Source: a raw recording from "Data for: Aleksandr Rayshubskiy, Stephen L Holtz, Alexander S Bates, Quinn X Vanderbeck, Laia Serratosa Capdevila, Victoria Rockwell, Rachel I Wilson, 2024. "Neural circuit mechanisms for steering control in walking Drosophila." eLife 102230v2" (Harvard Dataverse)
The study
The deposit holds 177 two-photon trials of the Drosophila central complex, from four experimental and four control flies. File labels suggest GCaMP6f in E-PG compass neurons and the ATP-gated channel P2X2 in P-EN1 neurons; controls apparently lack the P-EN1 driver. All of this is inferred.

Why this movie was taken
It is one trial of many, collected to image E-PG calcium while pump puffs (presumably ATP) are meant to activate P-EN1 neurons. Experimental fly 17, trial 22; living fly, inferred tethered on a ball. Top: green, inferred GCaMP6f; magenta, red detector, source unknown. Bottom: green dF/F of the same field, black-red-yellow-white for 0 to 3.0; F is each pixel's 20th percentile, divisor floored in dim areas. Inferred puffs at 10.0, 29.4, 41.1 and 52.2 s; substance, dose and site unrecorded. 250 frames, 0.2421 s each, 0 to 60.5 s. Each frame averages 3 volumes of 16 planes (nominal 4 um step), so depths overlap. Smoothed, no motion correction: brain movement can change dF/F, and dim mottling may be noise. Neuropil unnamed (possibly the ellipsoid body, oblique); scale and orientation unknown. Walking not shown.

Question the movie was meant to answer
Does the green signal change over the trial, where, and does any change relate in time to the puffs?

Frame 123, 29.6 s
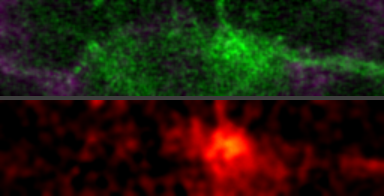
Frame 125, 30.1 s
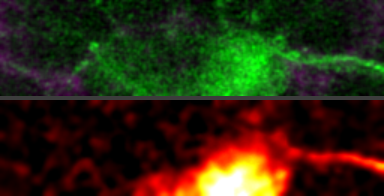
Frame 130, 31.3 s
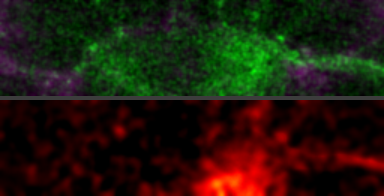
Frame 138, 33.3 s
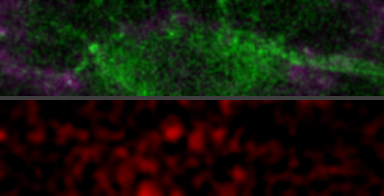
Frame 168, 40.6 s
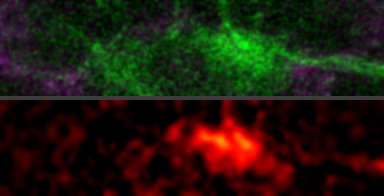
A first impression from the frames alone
Fibres rising from the arch seem to light up in order, each matching the active sector. Frames: the crest bump at 29.2 s comes with faint gain in a fibre above the crest. Shoulder bursts (29.6, 40.6, 46.2, 46.7 s) light a fibre above the shoulder. Low-flank surges (30.1, 42.8, 43.0, 53.5 s) instead show a short streak further out. At 58.6 s, when activity spans crest and shoulder, the crest-side fibre gains signal again. The notes follow only the shoulder fibre. Knowledge: E-PG neurites run from ring sectors toward the protocerebral bridge in an orderly map. Inference: these may be sector-specific bundles, so bump position could be read outside the neuropil, including for sectors outside the field. The crest and outer streaks are weak and could be noise or depth overlap.

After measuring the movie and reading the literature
Compass-cell fibres light up with their ring sector
In one fly's internal compass, an outer fibre outside the ring brightened every time the lower ring was active and a fibre above the shoulder did so in under half of that region's bursts, as known wiring would predict, while the fibres above the crest changed too faintly to see in single bursts.

What cannot be tested here comes first. Each frame averages 16 planes and three volumes, so a fibre cannot be assigned to a depth or traced to a cell, and axial movement is unmeasured. The control fly was too quiet to test absence and the fly 19 movie is unusable.

The compass (E-PG) neurons have dendrites in wedges of the ellipsoid body and send processes to the protocerebral bridge and gall. The reader proposed that fibres leaving the arch light in order, each matching its own sector. In fly 17 the contrast between two of them is firm. The outer spot lit in 10 of 10 episodes in which the lower ring dominated and in 1 of 27 others; the shoulder fibre lit in 11 of 27 crest or shoulder episodes and 2 of 10 lower-ring ones. The dissociation repeats in both trials (p 0.0005), and survives local background subtraction and removal of whole-field brightness.

The rest is weaker. The shoulder fibre lit in only 6 of 15 shoulder episodes and 5 of 12 crest ones, so it is not specific to the shoulder. The two crest strands lit in 1 of 24 strand-episodes; their average preference for the crest is present in both trials but small, and background subtraction creates side lobes of similar size. Of the named moments, 29.6 and 46.7 s hold for the shoulder fibre; 40.6, 46.2 and 58.6 s do not. The outer spot's relation drops to r 0.16 and 0.36 away from puffs. Fly 23 shows the shoulder-outer dissociation in 1 of 2 trials (p 0.028, 0.113).

Depth averaging could contribute: background beside the fibres follows the same sectors. It does not readily explain peaks centred on visible fibres, or an untuned visible strand. Sub-pixel applied shifts argue against in-plane motion, though raw single-frame estimates reach 1.9 pixels.

The nearest papers opened, PMC9477501 and PMC5440168, already give an ordered wedge-to-bridge map and matching bridge bumps, so activity in the connecting neurites is expected. The source paper, in the passages read, measures only the ring. What is left is a measurement in passing fibres, and one after-the-fact lead: across the lateral tract, preference runs bottom, shoulder, crest in 3 of 4 trials from two flies, though not in fly 23 trial 6. Gall arbors have been described as non-stereotyped. Single planes and tracing would decide whether that order is real.

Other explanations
(1) Light from other depths, through the 16-plane, 3-volume average, as sole cause: ~12%; as a contributor: likely. For: flank boxes also follow the sectors (outer spot flank r 0.49 bottom, shoulder flank 0.37 shoulder); the averaging could by itself place an out-of-plane process over a fibre; a further bottom peak sits at x~267-268, off any ROI I drew. Against: main peaks sit on the visible fibres; the visible x=143 strand shows no tuning. Lag does not decide: the bouton lags by ~0.24 s but so does its background, 0.17-0.19 s. (2) Motion or focus: ~4%. Applied shifts <=0.4 px (main), <=1 px (trial 21), but these were median-filtered; raw single-frame red shifts reach 1.9 and 1.5 px, so single-frame events are less safe. Axial movement unmeasured. Neighbouring fibres with opposite preference argue against it. (3) Whole-field brightness: ~2%; it does correlate with the outer spot (0.49, 0.46) and upper tract (0.91, 0.85), but partial correlations keep opposite signs. (4) Chance or overlap with the shoulder for the crest strands: ~45%. (5) Other labelled cells following the bump: not excludable here.

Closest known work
Nearest: PMC9477501 (opened by keyword): connectome; EPG neurons map ring wedges to matching left and right bridge glomeruli, so a ring bump becomes two bridge bumps, which it cites as observed. Same ordered map; differs because it is wiring, not activity in the fibres between. PMC5440168 (opened): same map, predicts synchronous bridge bumps, images E-PG calcium in the gall (dissected brains, P-EN stimulation), states that gall arbors show no stereotyped pattern; no fibre tuning in passages read. PMC6283239 (opened): cell type with ring wedge, bridge and dorsal/ventral gall. PMC6386519 (opened): R60D05-LexA labels E-PG, projecting to gall. PMC12279373 (opened): source, ring only. Left as new: sector preference measured in passing fibres, and the ordered lateral tract; not found in ten searches, which is weak evidence of absence.

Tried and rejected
Whole-field brightness as cause. Measured in-plane motion as cause. Puff-only effect: rejected for the shoulder fibre, not rejected for the outer spot and bouton. Lag as proof against bleed: indecisive. One fibre per sector: not supported. Crest strands lighting per event: 1 of 24 strand-episodes. Left strand x=143: no tuning. Fly 19 as no-puff test: unusable. Control fly 01 as absence test: too little activity.

